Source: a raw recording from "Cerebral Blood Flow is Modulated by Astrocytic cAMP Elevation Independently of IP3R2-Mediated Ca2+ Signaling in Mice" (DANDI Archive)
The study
Astrocytes wrap the brain's blood vessels. The authors ask whether raising cAMP in mouse cortical astrocytes changes vessel diameter, and whether this needs calcium release through the IP3 receptor type 2. To raise cAMP they use bPAC, a bacterial enzyme that makes cAMP under blue light.

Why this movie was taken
It is one of many recordings, from the comparison group for the bPAC mice; it was not chosen for what it shows and may be uneventful. An awake female C57BL/6j mouse, 11 weeks old, gets a 1 s blue-light pulse at 18.9 to 19.9 s; the even flash then is light leaking into the camera. Somatosensory cortex is seen from above with a one-photon macroscope. Astrocytes carry Pink Flamindo, which brightens as cAMP rises; vessels are dark and single cells are not resolved. Left: fluorescence. Right: smoothed change from the first 18 s (mid-grey none, white brighter, black dimmer; -12% to +12%). The clip is an excerpt, 0 to 119.2 s, 150 frames about 0.8 s apart, each averaging 4 raw frames. Blood volume, movement and bleaching also change brightness; motion and bleaching are uncorrected. Scale not recorded; the view may be rotated or mirrored.

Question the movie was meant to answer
What, if anything, happens to the brightness of the tissue and vessels after a blue-light pulse in a control mouse?

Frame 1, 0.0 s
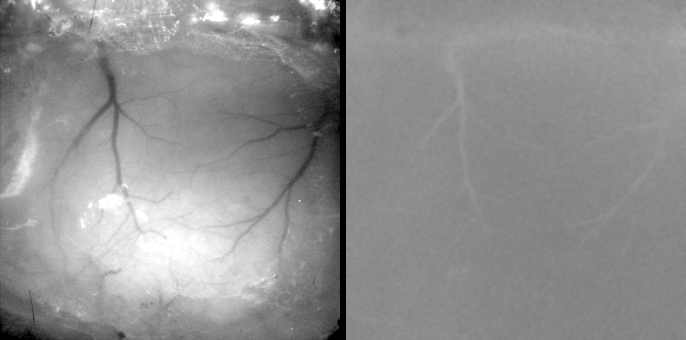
The living cortex here is a partnership between astrocytes and the vessels they wrap. Pial vessels branch over the surface and connect with vessels that enter the tissue, where astrocyte endfeet sheathe them. Vessel tone is set by contractile mural cells, which respond to signals from neurons, endothelium and astrocytes, and in an awake mouse it also fluctuates with arousal and movement. Pink Flamindo in the astrocytes reports cAMP as a pooled glow, and blood absorbs that light, so the vessel trees stand out dark. Brightness therefore reflects both cAMP and blood volume.

The blue pulse will test what light alone does in this comparison animal, presumably without bPAC to turn it into cAMP: heating, sensory arousal or a direct optical effect on the sensor could still matter.

The cortex is now at rest, before any pulse. The tissue sits close to its baseline average, slightly above it, with no local hotspot that would suggest a cAMP rise. The larger vessels are a little brighter than their own average, so they probably hold slightly less blood, or are slightly narrower, than later in the baseline. Spontaneous vascular fluctuation would fit, though small tissue movement could contribute. This view cannot separate arteries from veins with confidence.

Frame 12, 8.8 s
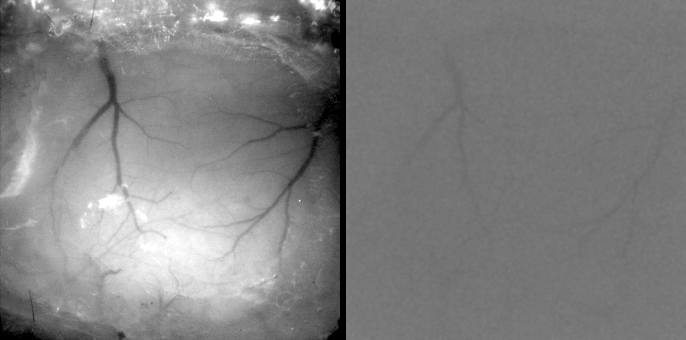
The cortex's blood content is fluctuating spontaneously, with the blue pulse still ten seconds away. The vessels' slight early brightness faded within about 1.6 to 3 s, and both trees then stayed near baseline until 7.2 s. By 8.8 s both have darkened together, while the tissue between them has dimmed by roughly a percent.

The simplest reading is a small rise in blood volume: fuller or slightly wider vessels absorb more light at the surface, and fuller capillaries below would dim the tissue. Because both trees change together, the driver is probably shared, such as arousal, movement or a systemic pressure change, rather than a local astrocyte signal. A fall in astrocyte cAMP could dim the tissue, but would not readily explain the stronger dimming along vessels. A small shift in brain position or focus remains possible, and this single late frame cannot show whether the change will last. Any response to the pulse must exceed this resting variation.

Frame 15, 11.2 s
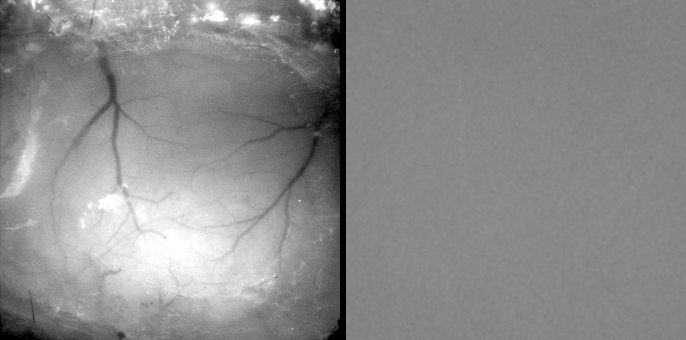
The cortex has reversed its brief filling, so the dimming at 8.8 s was a passing fluctuation rather than the start of a sustained dilation. The surface vessels recover first: by 9.6 s their darkening is almost gone, while the tissue between them is still about a percent dim. The tissue passes baseline by 10.4 s and is slightly above it at 11.2 s. This order would fit pial vessels giving up their extra blood a little before the capillaries and deeper vessels do, although one frame of lag is thin evidence.

At 10.4 s one tree's central trunk becomes slightly brighter than its baseline, then fades. It may have narrowed slightly past its resting width, but a small tissue shift could do the same. The later tissue brightening is even and has no astrocyte hotspot, so lower blood volume or a global light change explains it as well as cAMP would. All of this precedes the blue pulse.

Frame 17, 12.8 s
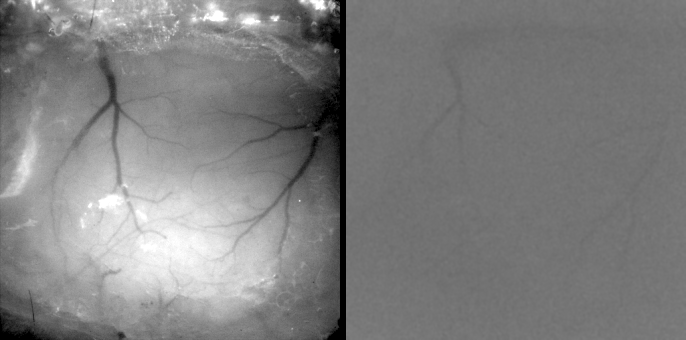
The cortex is filling with blood again, about 4 s after the previous peak and still before the pulse, so this resting brain repeats such swings on its own. The surface vessels lead: by 12.0 s the central trunk has darkened along most of its length while the tissue has barely dipped below baseline, and by 12.8 s the tissue is down by roughly a percent. Vessels also led the recovery earlier, which strengthens the idea that pial blood volume changes just before that of the capillary bed.

The filling is not uniform. The trunk's far end darkens and fades within a frame, while its upper part and side branches stay dark and the second tree becomes clearer. Pressure or tone may be shifting between segments, but slight brain movement could also do this. A broad dark band near the window edge may be a large vein or sinus filling, or a focus change. The even tissue dimming gives no sign of a local astrocyte cAMP change.

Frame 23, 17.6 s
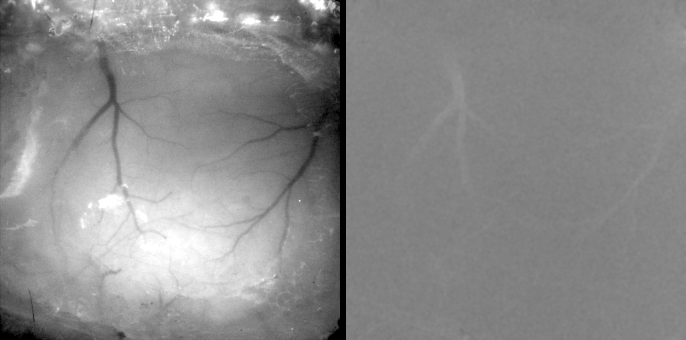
The cortex is losing blood again just before the pulse, this time to below its resting level. By 13.6 s the filling has mostly faded from both trees, and the brain then hovers near baseline for about 2 s, with the second tree briefly a little dark again at 15.2 s. From 16.0 to 16.8 s the first tree's trunk and branches brighten while the tissue is still slightly dim. By 17.6 s both trees are clearly brighter and the tissue has risen by roughly a percent or two.

Vessels lead once more, so mild pial constriction followed by lower capillary blood volume is the likely course, probably driven by arousal or blood pressure. The trees do not start together, however, so a shared drive may act on segments with different tone. Added stray light would also lift dark vessels most, but would not explain the first tree's early start. An astrocyte cAMP rise is not needed. The pulse will therefore arrive on a moving baseline.

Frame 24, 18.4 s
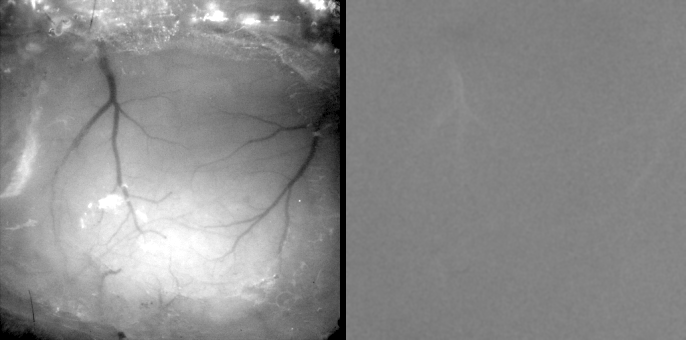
The cortex's surface vessels are part-way through refilling in the last frame before the pulse, so the emptying at 17.6 s is already passing its peak but has not ended. The first tree's upper trunk has lost nearly half of its extra brightness, and its far end has merged with the tissue. The second tree has faded less, and its main vessel and side branch can still be made out. These segments probably still hold a little less blood than their resting average. The broad band near the window edge, which brightened with the vessels, has returned to baseline.

The tissue between the trees stays where it was, a fraction of a percent above baseline, so the surface vessels are changing ahead of it again. A relaxing vessel wall or a small recovery in pressure would explain this; the vessels hold their position, which makes brain movement an unlikely cause. No astrocyte cAMP change is evident. The light therefore arrives with tissue near baseline but with vascular tone still shifting, so a small vessel change soon afterward need not be caused by it.

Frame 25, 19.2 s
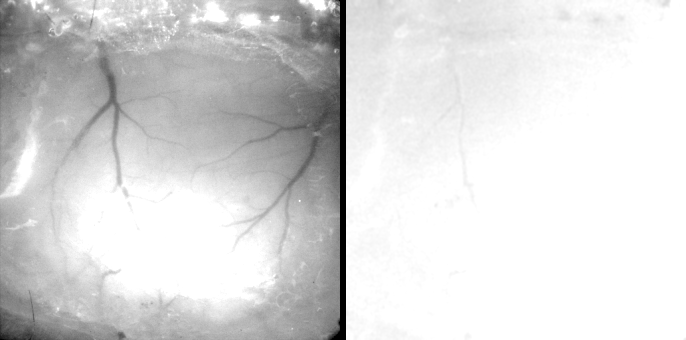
The cortex is now receiving the blue pulse, and the near-instant brightening is mainly light reaching the camera, not a readable rise in astrocyte cAMP. The field lifts within one frame, and most of the change map exceeds its range. Any response of Pink Flamindo to blue light, as reported for some related red sensors, would be buried in this flash.

The first tree's trunk and a branch gain proportionally less brightness than the nearby tissue. Blood absorbs blue light strongly, so haemoglobin probably blocks part of the pulse or the glow it excites; dilation is not needed. This also weakens stray light as an explanation for the vessel brightening at 17.6 s, since this leak does the reverse.

The visible segments keep their course and apparent width, while the finer branches disappear in saturation. In other work, light alone can warm cortex and relax arterioles over seconds, so the useful test starts once the light is off.

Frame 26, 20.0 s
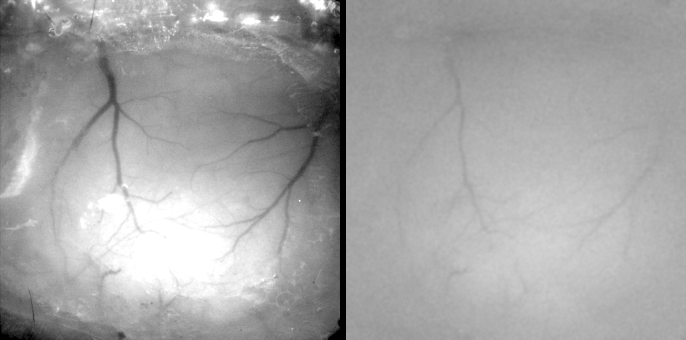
The cortex comes out of the pulse with its vessels essentially unchanged in width and position, as the fluorescence falls in one frame from saturation to about five percent above baseline. A drop this fast is the lamp switching off; cAMP breakdown in astrocytes would probably take longer.

The remaining brightness is broad and stronger toward the brightest part of the window, with no patches that would suggest groups of astrocytes responding. It is about two fifths of the gain in the previous frame, roughly what the last moments of the pulse would leave when averaged into this one, so no change in Pink Flamindo itself is needed. In cultured cells, blue light changed this sensor little without a light-driven cyclase [PMC5544736]. A small cAMP rise hidden under the tail cannot be excluded, but would have to outlast it to be credible.

Both vessel trees, including fine branches hidden by the flash, look darker than the tissue in the change map, yet they are still two to four percent above their own baseline. They probably share less of the added glow because blood absorbs it. Slight filling is possible, but no vessel has clearly widened, and any light-driven relaxation would need longer to appear.

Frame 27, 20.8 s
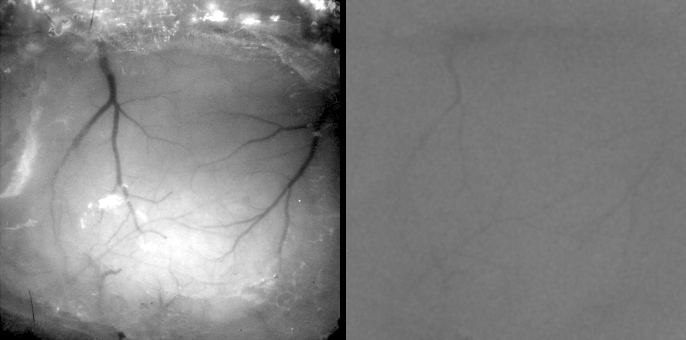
The cortex has lost the glow left at 20.0 s and now sits about a percent below its resting brightness. Astrocyte cAMP would be unlikely to rise and clear this fast and this evenly, so that excess was probably the tail of the pulse or a brief light effect on Pink Flamindo.

The lower part of the first tree's trunk has lost most of its relative darkness, which supports blood absorption as the cause there. Its upper trunk and side branch, the second tree's main vessel and a fine vessel running between the trees stay slightly darker than the tissue, so these segments may hold a little more blood.

Tissue and vessels dimming together resembles the spontaneous filling at 8.8 and 12.8 s and is no larger. A sensory or heat-driven dilation could begin about now, but slight movement or a small sensor change from the light also fits; only persistence would set it apart.

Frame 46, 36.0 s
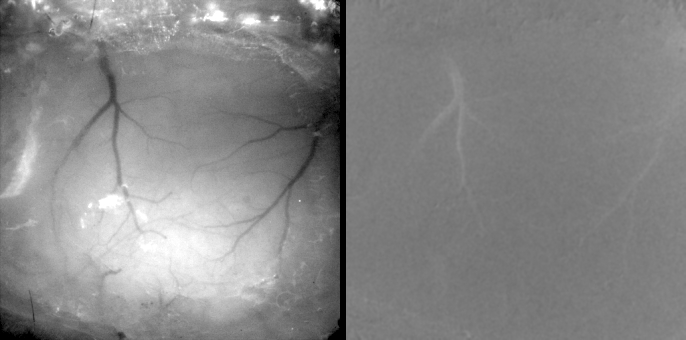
The cortex shows no lasting dilation after the pulse; its surface vessels instead return to small repeated emptyings. The extra blood at 20.8 s has left both trees by 22.4 s, with the fine vessel between them last to clear at 21.6 s. The first tree is already slightly brighter than the tissue at 22.4 s, less than 3 s after the light ends. Both trees then brighten at 26.4 to 27.2, 29.6 and 32.8 s, each time fading within a frame or two, and more strongly at 35.2 to 36.0 s. The second tree is always the fainter but follows the same timing, which points to a shared drive such as arousal or pressure.

The tissue swings with them. It sits one to one and a half percent dim between the emptyings, returns to baseline at 27.2 s, and nearly does so again at 35.2 s. Changing capillary blood volume fits this best, whereas bleaching alone could not recover so quickly. A small fall in astrocyte cAMP or a light effect on Pink Flamindo is not needed.

Swings of this size were present before the pulse, so spontaneous vascular activity is enough. The tissue shows no cAMP hotspot, and a heat-driven or sensory dilation, if any, is lost within this variation.

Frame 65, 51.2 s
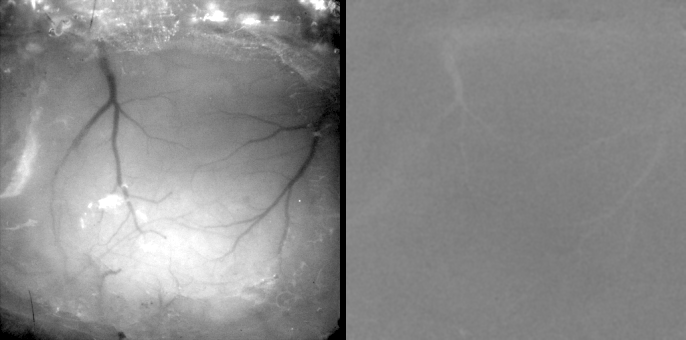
The cortex's surface vessels empty much further than at any time before the pulse, peaking at 38.4 to 39.2 s, refill by about 45 s, then empty again around 48.0 s. At the first peak both trees brighten into their side branches, and the first tree's upper trunk is about 8% narrower than at rest and absorbs roughly a quarter less light. Loss of focus would have widened it, so real narrowing, active or from outside pressure, is likely.

The first tree also shifts slightly sideways against the skull at this peak and settles back over several seconds. The mouse may have moved. In other awake mice, running quickly lowers blood content in large draining veins [PMC11931294], which would fit if this trunk is a vein, though neither vessel type nor behaviour was recorded. At 44.8 to 45.6 s the trunk beyond its fork and a side branch are slightly darker than tissue, probably briefly fuller. The second emptying is smaller in the first tree but as large in the second, with no clear narrowing of the trunk; it is fading at 51.2 s.

The broad band near the window edge, dark at 12.8 s, brightens with the trees, which favours a large vein or sinus. Tissue between vessels changes far less and shows no cAMP hotspot. The peak comes nearly 20 s after the light; a delayed effect cannot be excluded from one pulse, but movement or arousal fits better.

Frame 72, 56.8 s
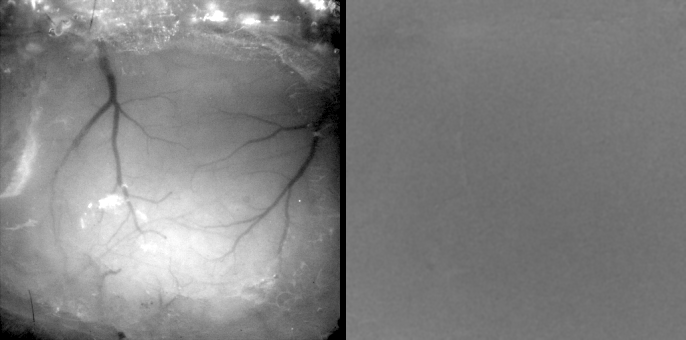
The cortex ends its second emptying abruptly: between 51.2 and 52.0 s the surface vessels regain blood and the tissue begins to dim, reaching about a percent below baseline at 52.8 s. The first tree's trunk beyond its fork and its far branches overshoots, turning slightly darker than the tissue at 52.0 to 52.8 s, while the second tree simply fades to match its surroundings. Those segments probably relaxed or filled a little more; the trunk does not move sideways at the time, so a brain shift is a poor explanation. The contrast is nearly gone afterward, with only a faint bright trace along the trunk and the second tree's main vessel at 53.6 and again at 56.0 s.

The tissue also wavers, recovering to about half a percent dim at 53.6 s and falling to a little over one percent by 56.8 s, slightly deeper in the brightest region. Fuller capillaries fit best with the refill, and slow bleaching may add to it. Lower astrocyte cAMP cannot be excluded. Nothing suggests a delayed cAMP rise or lasting dilation over 35 s after the pulse.

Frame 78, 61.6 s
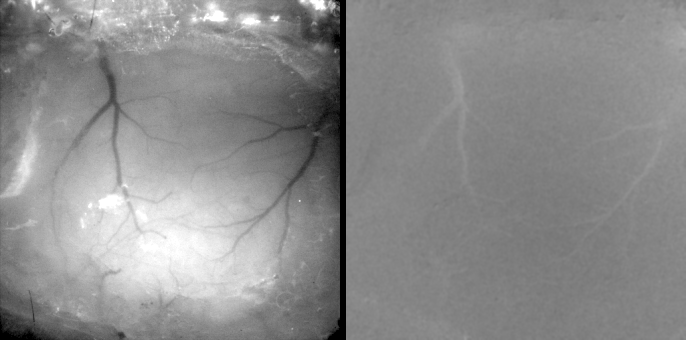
The cortex empties of blood once more, over 40 s after the pulse, after about 3 s in which the surface vessels stay close to baseline. A faint brightening of the first tree's trunk and the second tree's main vessel at 57.6 s dies away by 59.2 to 60.0 s. The sustained change arrives between 60.8 and 61.6 s, when both trees brighten together. At 60.8 s the second tree's main vessel shows a light and a dark line side by side without a net gain, as a very small displacement would produce, so it does not show that this tree leads. Their shared timing favours a common drive such as arousal or pressure. The first tree's upper trunk is also about 7% narrower than at rest, which makes mild constriction or outside compression likely.

The tissue is about one percent dim until 60.8 s, then rises to slightly above baseline in the same frame as the vessels. Such a fast recovery favours draining capillaries and makes bleaching a minor part of the dimming at most. The rise is broad and stronger toward the window's edges, where a large vein may be emptying, with no astrocyte cAMP hotspot.

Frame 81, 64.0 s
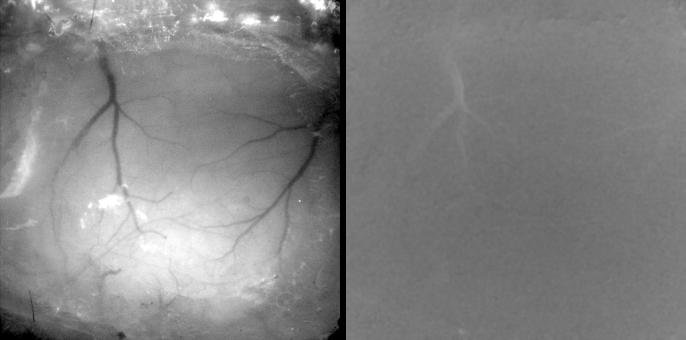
The cortex's emptying deepens for one more frame and then reverses unevenly. At 62.4 s both trees are still bright, the upper trunk of the first is at its brightest, and the tissue reaches nearly a percent above baseline. The second tree regains its blood first: its main vessel fades at 63.2 s and almost merges with the tissue by 64.0 s. The first tree's upper trunk and the branches near its fork stay brighter than the tissue through 64.0 s, so these segments probably still hold less blood than at rest. Further along, the trunk's far end and several fine branches turn faintly dark at 63.2 s, as if filling while the upper part remains emptied.

At 62.4 to 63.2 s the upper trunk brightens as two parallel lines, one along each edge, and its width is some 8 to 10% below rest while its centre stays put. Walls drawing inward on both sides would do this; a sideways shift would not, and a focus change would widen the vessel. By 64.0 s it has regained about half of that loss.

The tissue dims evenly to about one percent below baseline by 64.0 s. Capillary refilling is enough to explain this; no local astrocyte cAMP change is evident.

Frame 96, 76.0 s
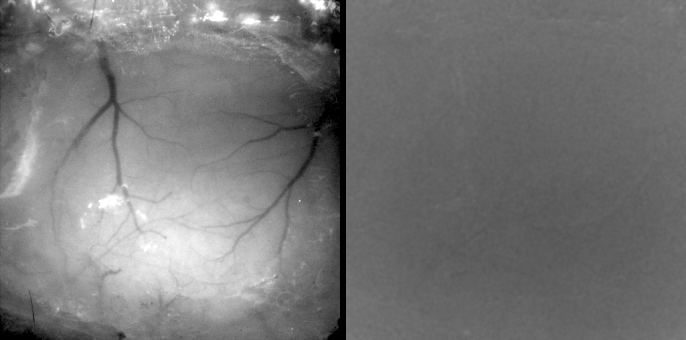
The cortex passes through several cycles of refilling and emptying, about 45 to 56 s after the pulse. The first tree regains most of its blood by 65.6 s, both trees brighten again at 66.4 to 67.2 s, and by 68.0 s the first tree's lower trunk and a fine branch are faintly darker than the tissue while the second tree merges with it. A longer emptying then builds from 69.6 s, clearer in the first tree, and both brighten into their branches at 73.6 s. By 76.0 s most of that is lost, though the first tree's trunk remains faintly bright. The two trees keep the same timing, so shared arousal or pressure changes acting on mildly different vessel tone still explain this best.

The tissue comes within half a percent of baseline at 67.2 s, but recovers only to about one percent below it during the 73.6 s emptying, then dims to roughly two and a half to three percent below as the vessels refill. Fuller capillaries explain the fast step, but the incomplete recovery leaves room for slow bleaching or slightly lower astrocyte cAMP. No local cAMP rise appears, and neither tree holds a lasting dilation.

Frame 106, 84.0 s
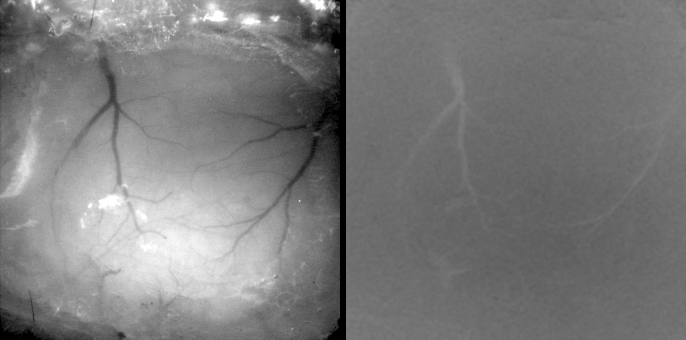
The cortex's surface vessels lose and regain blood three times in 8 s, at 77.6, somewhat less at 80.0, and again at 84.0 s, when both trees and a short vessel beyond the first tree's tip brighten about as much as at 77.6 s. Between them the vessels fade toward the tissue, with the first tree's trunk keeping a faint trace longest. These swings are 2 to 4 s apart, at or beyond the fast end of the vasomotion range of 4 to 20 s per cycle studied in awake mouse cortex [PMC12361817], so fleeting arousal or pressure changes are more likely than a slow vasomotor wave. The vessels barely change position, so brain movement is a small contributor at most.

The tissue does not follow fully. It lightens to about one and a half percent dim at 77.6 s but stays near two percent dim even at 84.0 s, whereas it returned to baseline during the emptying at 61.6 s. This leaves room for a slow loss beneath the blood swings, deepest in the brightest tissue, which would fit bleaching; persistently fuller capillaries or lower astrocyte cAMP remain possible. No cAMP rise or lasting dilation appears a minute after the light.

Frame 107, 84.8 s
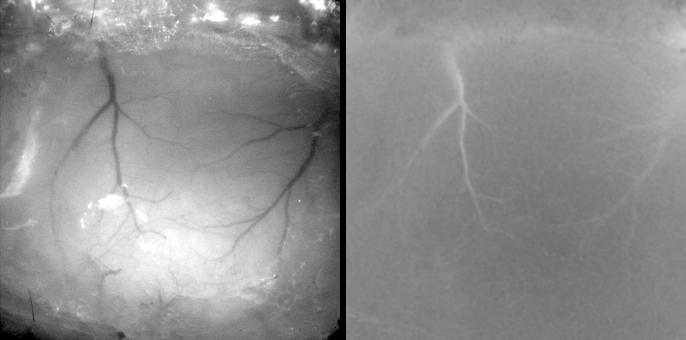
The cortex's surface vessels suddenly empty much further, and the tissue brightens in the same frame. The first tree's trunk and side branches more than double the extra brightness they had at 84.0 s, and the upper trunk is about 12% narrower than at rest and absorbs over a quarter less light. Its walls have probably been drawn or pressed inward, because loss of focus would have widened it. The second tree's main vessel and upper branches also lose blood, although the glow spreading from where it enters makes them stand out less.

The tissue between the trees jumps from about two percent dim to slightly above baseline, and only the brightest region stays a little below it. Much of the dimming at 84.0 s was therefore reversible, most likely blood in capillaries and deeper vessels. With the large change falling within one frame, this step cannot show whether surface vessels or tissue led.

The first tree is displaced slightly sideways against the skull, as in the emptying near 39 s, so the mouse may have moved; the brightening band at the window edge would fit a large vein emptying then. Behaviour was not recorded. Such a fast, broad rise, 65 s after the light, is poor evidence for astrocyte cAMP.

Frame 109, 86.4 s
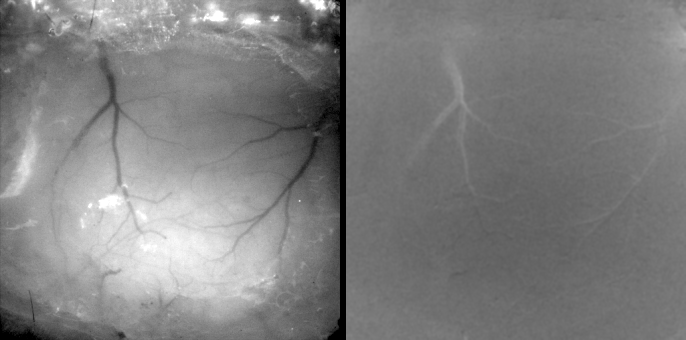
The cortex's deeper blood volume recovers before its surface vessels do. Tissue between the trees loses the rise seen at 84.8 s, dropping just below baseline at 85.6 s and to about one and a half percent below at 86.4 s. Capillary refilling is probably enough to explain this, and a rise that vanishes within two frames makes sustained astrocyte cAMP signalling unlikely.

The surface network refills only in part. Both trees give back a third to a half of their extra brightness by 85.6 s and then hold there at 86.4 s, with the second tree still visible as thin lines. The first tree's far trunk fades completely, and a short vessel beyond its tip turns slightly dark, so it probably overfills a little. The upper trunk and the branches at its fork stay brighter than tissue. The trunk is still some 8 to 12% narrower than at rest and shows faint paired bright edges, which fits persistent narrowing, while its sideways displacement is settling back.

Tissue refilling while the upper trunk remains narrowed does not fit a simple order in which pial vessels always change first.

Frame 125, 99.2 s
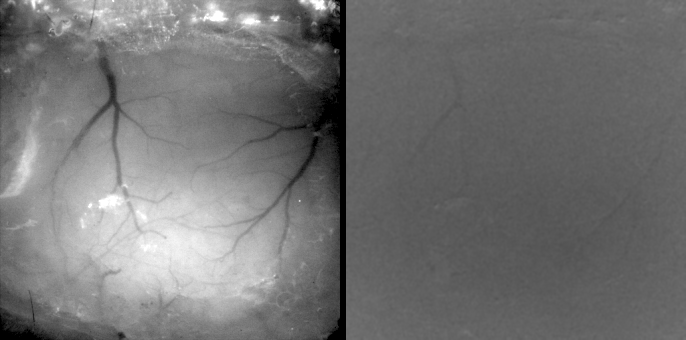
The cortex's surface vessels empty again briefly, finish refilling, then swing through two smaller emptyings and end slightly fuller than at rest, about 80 s after the pulse. Both trees brighten once more at 87.2 to 88.0 s, with the first tree's trunk still narrowed and the tissue recovering to under a percent dim, while a few fine vessels beyond its tip stay dark. The upper trunk and fork are the last to regain blood, still bright at 88.8 s, back to about their resting width by 89.6 s and nearly merged with the tissue by 90.4 s. Both trees empty faintly at 92.8 s and again at 96.8 s. At 95.2 s the second tree's main vessel shows paired light and dark lines, more like a tiny displacement than filling. Real filling appears at 98.4 s, when the first tree turns faintly darker than the tissue out to its far end, and persists weakly at 99.2 s, with the second tree weaker.

The tissue dims with each filling, to about three percent below baseline at 99.2 s, and recovers only partly at 96.8 s. Fuller capillaries explain the fast part; bleaching may add a slow deficit, and lower astrocyte cAMP remains possible. The late vessel darkening resembles the pre-pulse fillings but is fainter, so it is poor evidence for a delayed light-driven dilation.

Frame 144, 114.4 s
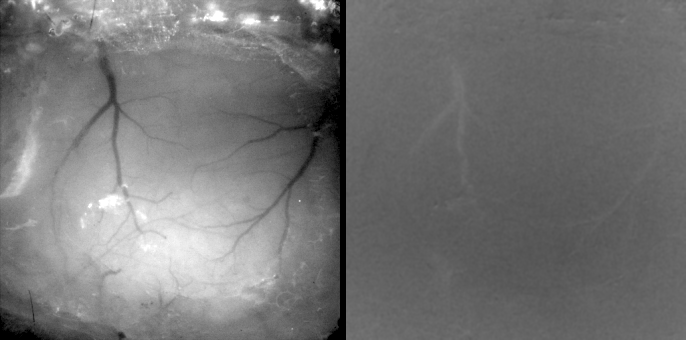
The cortex's surface vessels empty and refill several more times, about 82 to 95 s after the pulse, with no lasting dilation. The slight fullness at 99.2 s has gone by 101.6 s, when the first tree brightens mainly beyond its fork, and this weakens by 104.0 s. Both trees then empty at 105.6 to 106.4 s, refill at 107.2 s, empty again at 108.0 to 108.8 s and refill by 109.6 s. At the two refills a thin dark line runs along the trunk into the far branches. The trunk keeps its position, so this is more likely blood returning to a vessel still slightly narrowed than a sideways brain shift. From 111.2 s both trees brighten more steadily through 114.4 s, the second fainter. Mild constriction or lower pressure is the likely cause.

The tissue dims with each refill and partly recovers with each emptying, from about two percent below baseline at 106.4 s to three and a half at 110.4 s. It stays near three percent dim at 114.4 s even with the vessels emptied, unlike at 84.8 s. The deficit is deepest in the brightest tissue, which strengthens the case for bleaching; fuller capillaries or slightly lower astrocyte cAMP remain possible. No cAMP rise appears.

